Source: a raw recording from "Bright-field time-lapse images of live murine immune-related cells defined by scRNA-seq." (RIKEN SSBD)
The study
Single live mouse cells were filmed in bright field, then isolated by an automated cell picker and profiled by single-cell RNA sequencing, which gave each cell its type. One set covers three cell lines (T cell, leukemia, hematopoietic progenitor); the other covers primary blood CD4+ T, CD8+ T and B cells.

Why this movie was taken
It is one of many recordings in a collection pairing label-free movies with sequencing-defined cell types; it was not chosen for any event. It shows one cell assigned to the T cell line, apparently imaged in a mixture of the three lines (inferred from the file name). Nikon Ti2-E inverted microscope, 20x objective, greyscale transmitted light, one focal plane. There is no reporter: brightness is optical contrast and depends on focus. 30 frames, 1 min apart, 0 to 29 min. The field is a 32 x 32 µm crop, apparently re-centred on the cell in each frame (inferred), so travel across the dish cannot be read. Frames were enlarged 4x (0.08 µm per pixel as shown; original 0.32 µm) with fixed contrast; none dropped or averaged. No treatment, stimulus or control is recorded; medium, temperature and substrate are unknown.

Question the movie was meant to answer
What do the shape, size, outline and internal texture of this cell look like over 29 min, and does any of them change?

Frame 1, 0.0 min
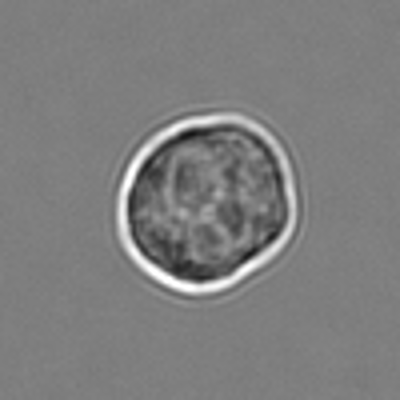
This is a single mouse T-line cell, a lymphocyte that grows in culture by repeated division. Its plasma membrane lies over a thin, contractile actomyosin cortex, and pressure from the cytoplasm against that cortex tends to keep an unattached cell round. In lymphocytes generally, the nucleus fills most of the cell, leaving a narrow cytoplasm with mitochondria and vesicles. When such cells polarise to crawl, actin pushes out a leading edge and myosin contracts the rear. No stimulus is recorded here, so the movie probes spontaneous behaviour: whether the cortex holds its shape and how far the contents rearrange in 29 minutes. The cell's identity comes from later sequencing, not from its appearance.

At the start the cell is nearly round and about 13 µm across, well above the 6–7 µm typical of resting blood T cells and in keeping with a growing line. Its continuous, sharp edge suggests an intact membrane, and it has no lamellipodium, uropod or blebs, so it is not visibly polarised. One flank is flattened and slightly indented, probably from uneven cortical tension. Inside, curved borders surround darker rounded areas; these could be nuclear folds, nucleoli or vacuoles, which one unlabelled focal plane cannot separate. No condensed chromosome plate or cleavage furrow is evident.

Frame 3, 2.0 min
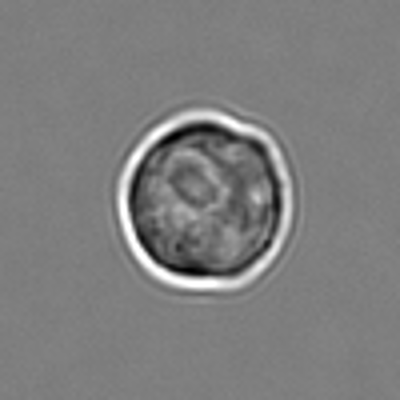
The cortex is remodelling locally within a minute or two while the cell keeps its overall size and stays unpolarised. The indented flank straightens by 1 min as the outline turns slightly angular, and by 2 min a shallow notch has formed on another side. Shifting actomyosin tension probably pulls some patches inward while others relax, which fits the earlier idea of uneven tension. No bleb or leading edge forms, so this is not yet crawling.

The contents rearrange too. The curved border seen at the start now reads as part of a rim around one oval body, about 4–5 µm long at its pale rim, which tilts between 1 and 2 min as the two rounded areas beside it fade. The body could be a large nucleolus, a nuclear lobe or a vacuole. It stays on the same side of the cell, so simple in-plane rotation does not explain the notch's new position, but rolling out of plane or a focus shift could account for much of the internal change.

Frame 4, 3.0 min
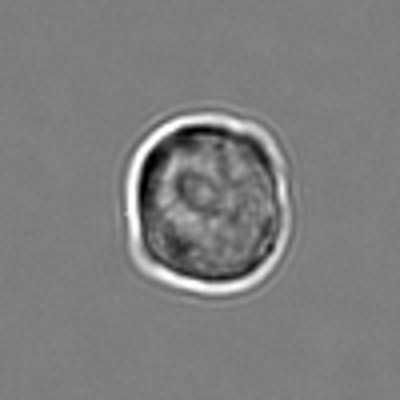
The cortex keeps reshaping the cell without choosing a front. The notch formed by 2 min is still in place but shallower, so that patch has probably begun to relax. Meanwhile the opposite flank flattens and meets the base at a blunt corner, and the side next to the notch dips slightly inward. The cell becomes a little narrower across these two flanks, by roughly 5%, with its length almost unchanged. Uneven actomyosin tension still fits best, although a rolling, irregular cell would also show a new profile. The blunt corner does not extend as a bleb or lamellipodium, so there is still no sign of crawling.

The oval body persists in the same region, which makes it a lasting structure rather than a chance overlap of contents. Its rim is less complete and its centre brighter, and a broader dark zone now lies under the flattened flank. Tilting or a small focus shift could explain these internal changes, so they do not settle whether it is a nucleolus, nuclear lobe or vacuole.

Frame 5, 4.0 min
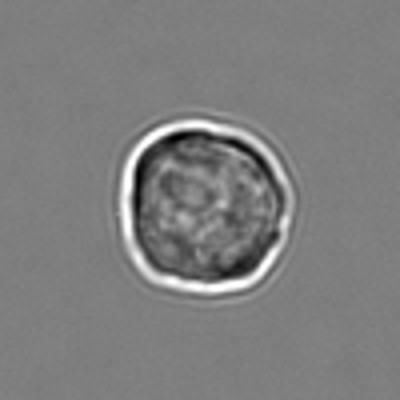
The cell reverses the previous minute's narrowing and becomes rounder, widening by about 5% as it shortens by about 3%. The change therefore looks more like redistribution of the same cytoplasm than swelling, although one plane cannot measure volume. The side that dipped inward at 3 min now bulges to a blunt angle, with a small new indentation just below it and a straighter flank leading to the base. The older notch is reduced to a faint step, and the opposite lower corner is rounding off. Probably cortical tension eases in some patches and rises in others, with cytoplasmic pressure pushing the relaxed side out. Rolling remains an alternative. The bulge is too broad and shallow to call a bleb or leading edge.

The oval body persists with lower contrast. The dark zone beneath the flattened flank thins while darker bands strengthen beneath the opposite side, consistent with tilting or shifting contents, or refocusing.

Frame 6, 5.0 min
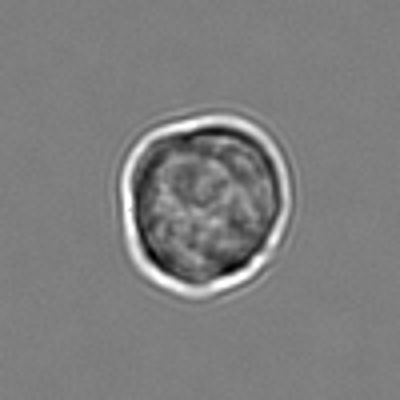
The cell lengthens by about 4–5% as it narrows by about 3%, undoing the previous minute's rounding. This back-and-forth suggests a fluctuating cortex rather than sustained polarisation. The flat base becomes a blunt point, the shoulder above the flattened flank now slopes, and the bulging side relaxes into a smooth curve. The small indentation beneath that bulge is replaced by a faint step nearer the base.

Local changes in actomyosin tension could do this. However, several features appear to shift in the same sense around the outline, and the oval body also moves slightly that way, so partial rotation or rolling is now a stronger alternative. The match is incomplete, so some real deformation probably contributes. The blunt point shows no thin, sheet-like extension, so it is not yet a leading edge.

The oval body looks rounder and its border clearer, but its rim is still about 4–5 µm across, much as in the first minutes. With no measurable growth and the nearby texture changing too, tilt or refocusing is the likelier cause.

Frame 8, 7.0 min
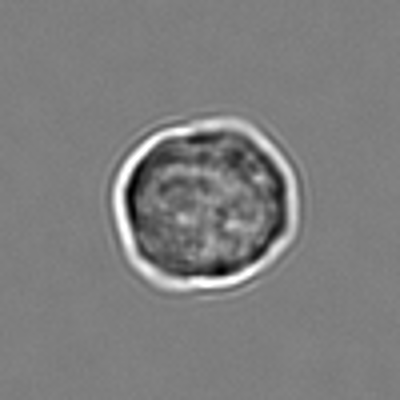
The cortex now deforms more strongly, then partly recovers within a minute. By 6 min the blunt base has become a corner displaced toward the flattened flank, and the opposite side bulges above a sharp indentation. By 7 min the corner is lower and rounder and the bulge is a blunt angle. A shallow step marks the margin nearest the oval body. Overall the cell is about 8% wider and 5% shorter than at 5 min.

Probably cytoplasm pushes out weak cortical patches before actomyosin draws them back. Short-lived blebs could do this, but the bulges are broad and no detached membrane is resolved. The base corner shifts while the opposite bulge grows nearly in place, so rigid in-plane rotation is less likely than at 5 min; rolling remains possible. Neither bulge persists as a front.

The oval body is still recognisable at 6 min but dissolves into nested arcs by 7 min, so tilt or refocusing is likelier than its loss.

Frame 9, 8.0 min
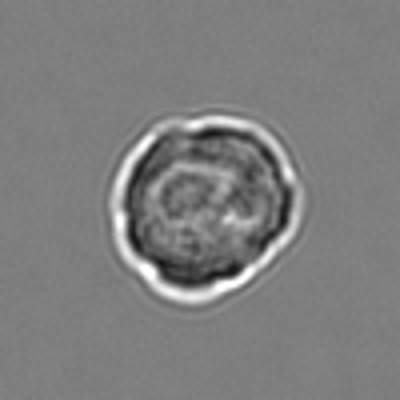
The cortex is now yielding at several places at once. The base pushes out into a rounded lobe pinched on both sides, the bulge on the side opposite the flattened flank rounds out below a sharp step, and the shoulder near the oval body swells beside its existing step. Probably cytoplasm presses out where the cortex is weak or loosely held to the membrane, while actomyosin holds the indentations between. The basal lobe looks the most bleb-like so far, but it is broad, and one plane cannot show whether membrane has detached. With protrusions on several sides, the cell still has no single front.

The outline is also about 3% wider and 9% longer than at 7 min, so its projected area rises by about 9% in one minute. This is not just the earlier trade of length for width. Slight flattening, rolling or a focus shift is likelier than such rapid swelling.

The oval body returns in the same region, with a clearer rim around darker, mottled contents. This supports tilt or refocusing, rather than loss, at 7 min.

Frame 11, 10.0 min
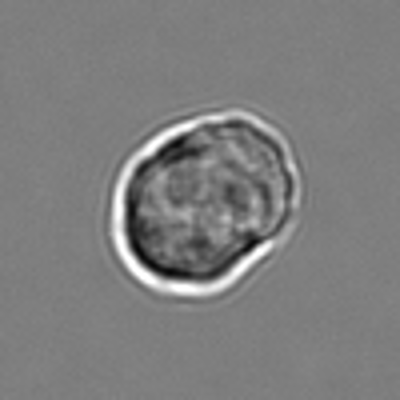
The cell now shows its first clear asymmetry, so it may be starting to polarise. By 9 min the basal lobe has been absorbed into a smooth base, while the side opposite the flattened flank pushes out a blunt point and a smaller lobe beside it. By 10 min these give way to a broad cap with a faint, slightly wrinkled margin, ending at a sharp step toward the base. The rest of the outline is smooth and strongly refracting, and the cell is longer along the axis through the cap.

Probably the cortex has weakened over that side while actomyosin keeps the remainder taut. The faint margin suggests thinner cytoplasm, as in a broad bleb or early spreading, though tilt could also weaken it. A dark arc parallel to it could be residual cortex or the nuclear edge. One minute is too brief to establish a front.

The oval body flattens at 9 min and fades by 10 min, but stays in its region.

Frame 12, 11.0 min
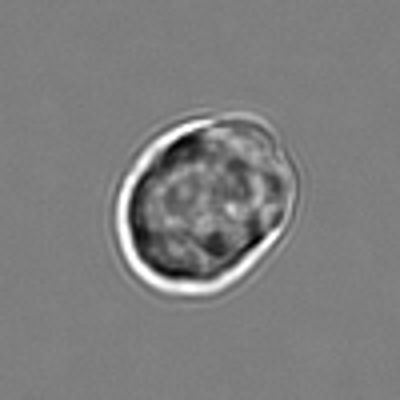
The asymmetry has now lasted a second minute, which strengthens the case that the cell is polarising, although two frames could still catch a slow bleb or a tilt. The cap's margin is thinner and fainter, and it has split into two shallow lobes with a small notch between them. The rest of the cell keeps a smooth, strongly refracting edge, and the sharp step on the base side has straightened so that the flank runs directly into the cap.

Probably the cortex stays taut around the body while cytoplasm fills a softer, thinner region at one end. The separate lobes suggest local blebbing or ruffling, but actin-driven spreading cannot be excluded. The projected outline is about 8% smaller, giving back most of the area gained at 8 min, while the cell remains elongated through the cap, so the cap is being reshaped rather than extended. The long axis has also turned by about 10° toward the top, so slow turning of the cell may contribute.

The dark arc behind the cap breaks into patches, making a continuous residual cortex less likely. A rounded, pale-rimmed body is clearer away from the cap, and a compact dark patch sharpens near the base; refocusing could explain both.

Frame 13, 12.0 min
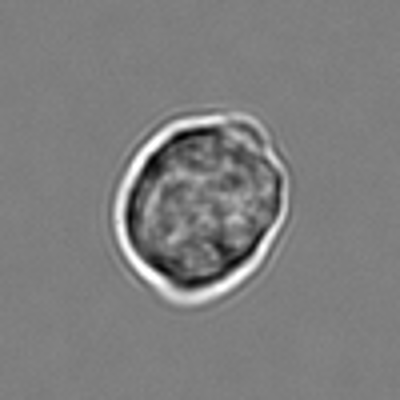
The cell regains a taut-looking edge over most of its cap but stays elongated, so the front suggested at 10 and 11 min is weakening while the asymmetry persists. The larger, lower lobe has pulled slightly inward and recovered a sharper refracting edge with a dark inner border. Only the smaller lobe keeps a faint, thin margin, still set off by a notch. Meanwhile the base pushes out as a blunt bulge, with a shallow dip beside it toward the flattened flank.

Probably an actomyosin cortex has re-formed or tightened beneath the relaxed membrane over the lower lobe. In other cells a bleb expands for about 10–30 s, then its re-formed cortex draws it back over 1–2 min (PMC4632591). Changes over a few minutes would suit a slow or repeated bleb, but they do not exclude spreading.

The long axis keeps its length, about 15 µm across the refracting margin, but has turned by roughly a further 10–15° in the same sense as before and now runs from the small lobe to the basal bulge. Partial turning of the cell, or bulging at neighbouring sites in succession, could explain this.

The pale-rimmed body is reduced to a long arc, but the dark patch near the base persists in a smaller form, suggesting reorientation or refocusing rather than wholesale mixing.

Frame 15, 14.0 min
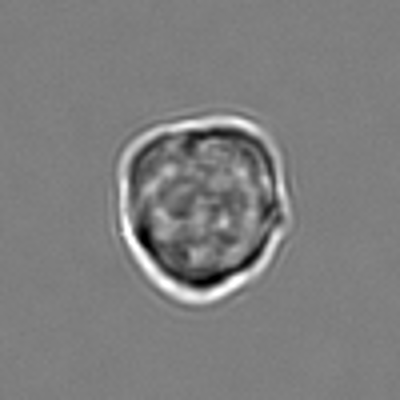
The cell stays elongated for one more minute, then rounds up by shortening, so the polarity suggested at 10–11 min has not been maintained. At 13 min the last faint lobe is a broad, rounded apex that still projects but now has a stronger refracting edge, probably because cortex has re-formed beneath it. The whole outline closely matches that at 12 min turned by about 10°. The long axis has turned steadily since 9 min, and the pale-rimmed body has moved the same way, toward the flattened flank, so partial turning or rolling of the cell now has real support. By 14 min the apex flattens and the cell loses about 6% of its length with little change in projected area, which fits cytoplasm being redistributed.

Elsewhere the cortex yields at new places. The weakly refracting corner at the shoulder at 13 min rounds outward by 14 min behind a fainter margin, beside a shallow dip with a dark patch beneath it. On the side where the cap first appeared, a blunt angle sharpens into a small point crossed by short dark lines, probably membrane or cortex folding as the surface retracts. A small bleb or ruffle is also possible.

The pale-rimmed body, about 5 µm across, is clear again at 13 min and partly breaks up by 14 min, again more consistent with tilt or refocusing than with its loss.

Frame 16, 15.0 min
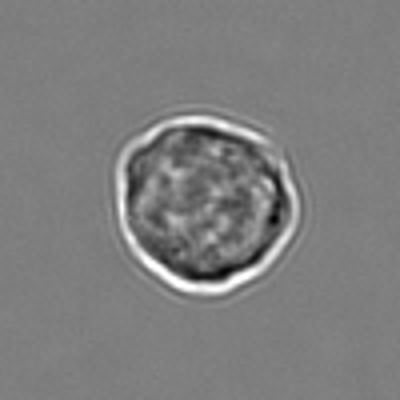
The cell yields again on the side where the cap first appeared, so cortical recovery has not left that side stably taut; because the cell may have turned since, this need not be the same patch of cortex. The small point has rounded into a broad bulge with a smooth, refracting edge, while compact dark spots remain about where its short dark lines were. Probably membrane and cytoplasm have moved out past a cortical remnant or fold, as in a broad bleb; this weakens my 14 min reading of the point as mainly a retraction fold. Between this bulge and the upper surface, a short stretch of margin now refracts weakly and looks interrupted, more likely a fold or tilted membrane than a rupture, since the cell does not collapse.

Elsewhere the base flattens, and the dip sharpens into a step closer to the shoulder. The cell is about 7% wider and 4% shorter with its projected area nearly unchanged, which again suggests redistribution of cytoplasm. The dip and weak margin could both reflect partial rotation, but the dark spots stay nearly in place, so deformation probably contributes.

The pale-rimmed body breaks into mottling, consistent with tilt or refocusing.

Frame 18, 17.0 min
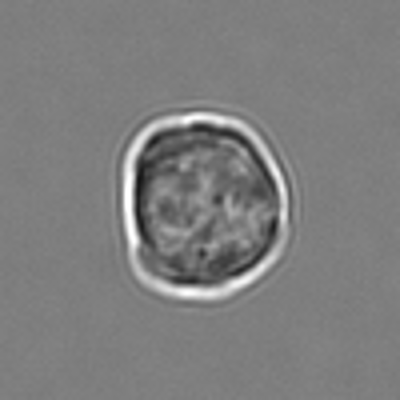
The cell draws in its former cap side again and yields at a new site, the corner between the flattened flank and the base. By 16 min the weak stretch of margin is smooth and strongly refracting, supporting a fold or tilted membrane over rupture at 15 min. The dip by the shoulder straightens, and the broad bulge shrinks to a small point enclosing one dark spot. By 17 min that point has rounded away, leaving a fainter margin over a short dark arc.

At the new corner, a rounded, pale lobe swells beyond a sharp step, while the flank's dark inner border continues inward behind it. Probably membrane has lifted over a cortical remnant and cytoplasm has filled the space; this is a clearer bleb-like arrangement than earlier bulges, although a tilted fold could mimic it. The cell is about 11% narrower and 5% longer than at 15 min, with cortical weakness still shifting rather than fixing a front.

A rounded, partly pale-rimmed body remains near the flattened flank, but tilt or refocusing prevents a secure match to the earlier one.

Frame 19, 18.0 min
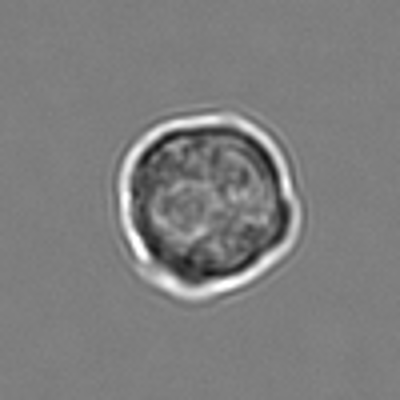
The cell draws in the corner lobe within a minute and yields again on its former cap side. Where the pale lobe stood, an oblique edge now cuts across the corner, roughly along the line of the dark border that ran behind the lobe. Retraction this fast supports the bleb reading at 17 min, probably through cortex re-forming under the membrane and contracting. A short, weakly refracting stretch outside that edge may be slack membrane left over, or a fold seen at a tilt.

Across the cell, a broad bulge now sits below a sharp step, with a thick dark inner border, so cytoplasm has probably moved into another weak patch. The base narrows to a blunt point and the flattened flank bows outward. The cell is about 10% wider and slightly shorter, again suggesting redistribution, though rolling could contribute.

A pale-rimmed body, about 5 µm across, is distinct again near that flank, making a lasting structure more likely, its identity still unknown.

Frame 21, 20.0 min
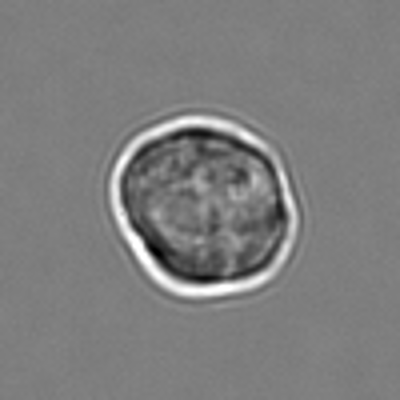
The cell resolves its latest bulge by spreading it along the margin, leaving a smoother, rounder outline by 20 min. At 19 min the bulge on the former cap side sharpens into a corner. A dark border runs inward behind it, around a small pale pocket, probably because membrane and cytoplasm moved out past a cortical remnant, as in the 17 min lobe. By 20 min the corner has gone, but the adjoining side toward the base has filled out, so cytoplasm was probably redistributed as well as drawn in. A short dark patch stays beneath the thinner margin there and could be residual cortex or a fold.

The slack-looking membrane at the opposite corner is gone by 19 min, leaving a smooth edge, which fits completed bleb retraction or a tilted fold turning away. The flank there then straightens as the surface above it bows out. Size changes by only about 3%, and no front forms.

The pale-rimmed body remains at 19 min but fades to partial arcs, so tilt or refocusing still limits tracking.

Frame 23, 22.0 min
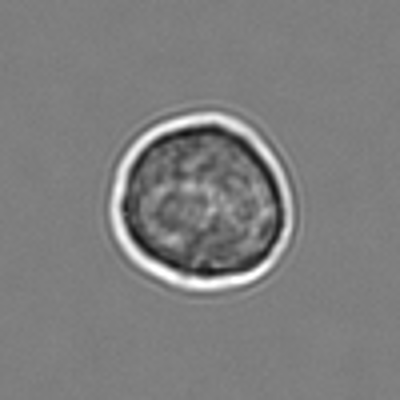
The cell pulls its surface into an almost continuous, strongly refracting outline by 22 min, a quieter phase after the repeated bulging. On the former cap side, the dark patch beneath the thin margin persists at 21 min and is gone at 22 min, as the margin smooths and its inner border becomes more even. Probably cortex has re-formed across the weak patch, although a fold turning out of focus could look similar.

The straight stretch between the flattened flank and base dips slightly at 21 min, then rounds outward by 22 min, while the surface above the former cap side straightens and meets the top at a blunt angle. Width and height fall only about 3%, so tension has probably been redistributed with little net contraction. No bleb or front is evident.

The pale-rimmed body reappears as an oval near the flattened flank at 21 min and looks rounder at 22 min. Its return supports tilt or refocusing, rather than loss, at 20 min, but does not identify it.

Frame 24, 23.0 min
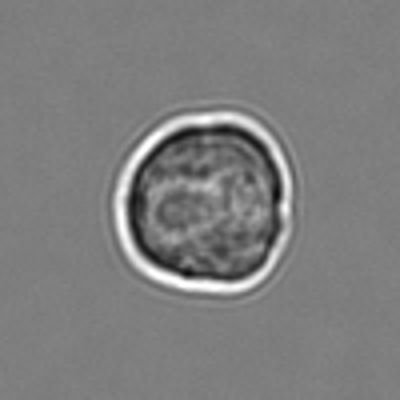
The cell's quiet phase ends within a minute, so the even cortex at 22 min was not a lasting settled state. The straight surface above the former cap side bows outward into a broad curve. Just below it the margin pinches into a small notch with a thinner, weakly refracting edge, and the blunt angle at the top gives way to a shallow dip. Probably cytoplasm fills a relaxed patch while actomyosin holds the indentations on either side. A fine arc now runs just inside the bowed margin. It could be cortex left behind as membrane lifted, but the nuclear edge or an optical fringe would look similar.

The base fills out near the former cap side and dips slightly beside it. Overall size changes by only about 2–3%, so this is local redistribution, with no front forming.

The pale-rimmed body stays near the flattened flank for a third successive minute, now more oval with a stronger upper rim. Its persistence through this reshaping argues against wholesale rolling, though not against slight tilt.

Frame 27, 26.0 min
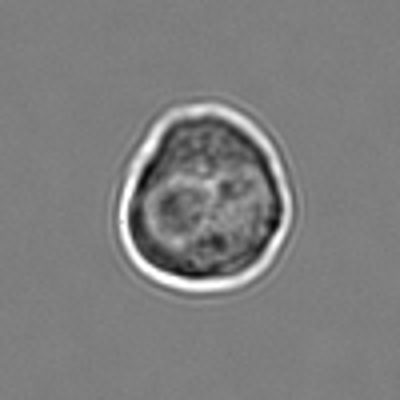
The cell gathers its upper end into a broad dome above a constricted shoulder, its clearest asymmetry since the 10 min cap. The notch on the former cap side closes by 24 min as the top becomes a blunt angle. By 25 min the cell is rounder, with a slight dip at the shoulder that deepens by 26 min as the cell narrows and lengthens by about 4–5% each. Probably actomyosin tightens the shoulder and cytoplasm shifts into the top. Mottled contents fill the dome and its edge still refracts strongly, so whole-cell deformation fits better than a clear bleb. One minute is too brief to call it a front.

The pale-rimmed body loses contrast at 25 min, then returns as a nearly complete ring about 5 µm across, with a dark spot beside it in all three new frames. The two keep their arrangement, which favours tilt or refocusing over mixing. A nucleolus or nuclear lobe remains possible, as does a vacuole.

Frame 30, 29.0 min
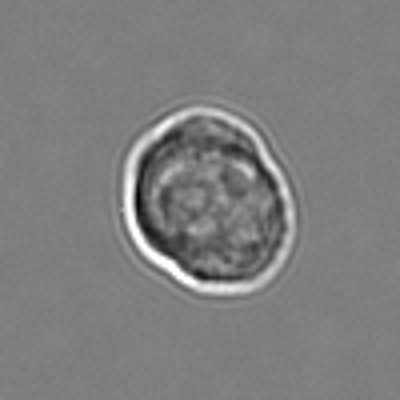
The cell does not turn its dome into a lasting front; instead its constriction shifts, and the outline is oblique by the final frame. At 27 min the surface dips on both sides below the dome, as a contractile band seen in section would. The dip on the flattened flank then sits lower, over a dark patch, at 28 min, and by 29 min the flank bulges where it had been and a dent lies near the base. Probably actomyosin tension moves along the cortex while relaxed patches refill. On the former cap side the dip weakens, then returns in nearly the same place, so rigid rotation alone does not fit, though tilt could contribute. Nothing suggests division.

The pale-rimmed body breaks up at 28 min and returns as an arc, beside a smaller rounded body; its identity remains unresolved.

Over 29 minutes the cell stays intact and similar in size, deforming repeatedly without sustained polarity.

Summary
The cell's shape reflects a balance between cytoplasmic pressure and a contractile actomyosin cortex beneath the membrane. That mechanism is known from other rounded cells (PMC4275901); no cortical protein is labelled here. The cell begins nearly round, about 13 µm across, and from 1 to 7 min its outline dents, flattens and refills locally. At 8 min it yields at several places and its projected area rises by about 9%, a gain largely lost by 11 min. At 10–11 min a faint-margined cap suggests polarisation. The cap's edge recovers from 12 min, but the cell stays elongated until 13 min while its long axis turns by about 40° from 9 to 13 min, then rounds up at 14 min. Bulging then shifts around the outline. The clearest bleb-like lobe appears at 17 min and is gone by 18 min, probably through membrane lifting and cortical recovery. After a smoother phase at 20–22 min, the cell gathers a dome above a constricted shoulder at 26 min, and the constriction shifts through 29 min. The cell stays intact and similar in size, with no lasting front and no sign of division. Tilt, rolling and focus may contribute throughout.

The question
The movie answers this partly. Outline and shape clearly change: the cell is nearly round at 0 min, angular at 7, elongated with a thin-margined lobe at 12, smooth at 22 and oblique with dents at 29. Projected size shows no sustained trend; width and length mostly change by 10% or less between frames, often in opposite directions, but one plane cannot give volume. The interior stays mottled, with a recurring pale-rimmed rounded body whose rim stays about 4–5 µm across. It lies below the shoulder in the early minutes and beside the flattened flank from 13 min, a shift of about 2 µm. Other detail changes every few minutes, but real rearrangement cannot be separated from tilt or refocusing. Two other T-line cells in the collection also reshape within minutes, one with much larger protrusions, while a third stays smoother, so restlessness is not unique to this cell, but a few cells cannot define the line.

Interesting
1. The side where the cap appeared yields repeatedly (10–12, 15, 18–19 and 23 min). This could mark a lastingly weak cortical patch or an abortive front. Confidence is moderate for bulging recurring on that side, but low that it is the same patch, because the elongated cell seems to turn from 9 to 13 min. That side's margin also refracts more weakly than the opposite one throughout, before the cap too, which could mean tilt; it is faintest at 10–11 min. Imaging F-actin, myosin and ezrin in 3D, every few seconds, with a surface landmark, would test it; inhibiting myosin should reduce bulging if it is pressure-driven.

2. The shoulder constriction at 26 min appears on both sides at 27 min, then shifts toward the base along the flattened flank. It could be a travelling contractile band; in mouse embryo cells, cortical waves circle the cell with periods of about 80–150 s (PMC8982894), which frames a minute apart would sample poorly. Confidence is low, because a rolling irregular cell could look similar. Following labelled myosin together with a surface landmark would separate the two.

3. The pale-rimmed body persists through the reshaping, but its move from shoulder to flank goes in the same sense as the turn of the long axis, so it may report slow turning of the cell or of its nucleus. It lies beside a dark spot at 24–26 min. It could be a nucleolus, nuclear lobe or vacuole. A similar faint-rimmed body lies in another T-line cell, whereas a third holds a sharply rimmed sphere that stays crisp, so a plain vacuole seems less likely here. Confidence is fairly high that a structure persists, low on its identity and on whether every sighting is the same one. DNA, nucleolar and endolysosomal dyes with z-stacks would decide.

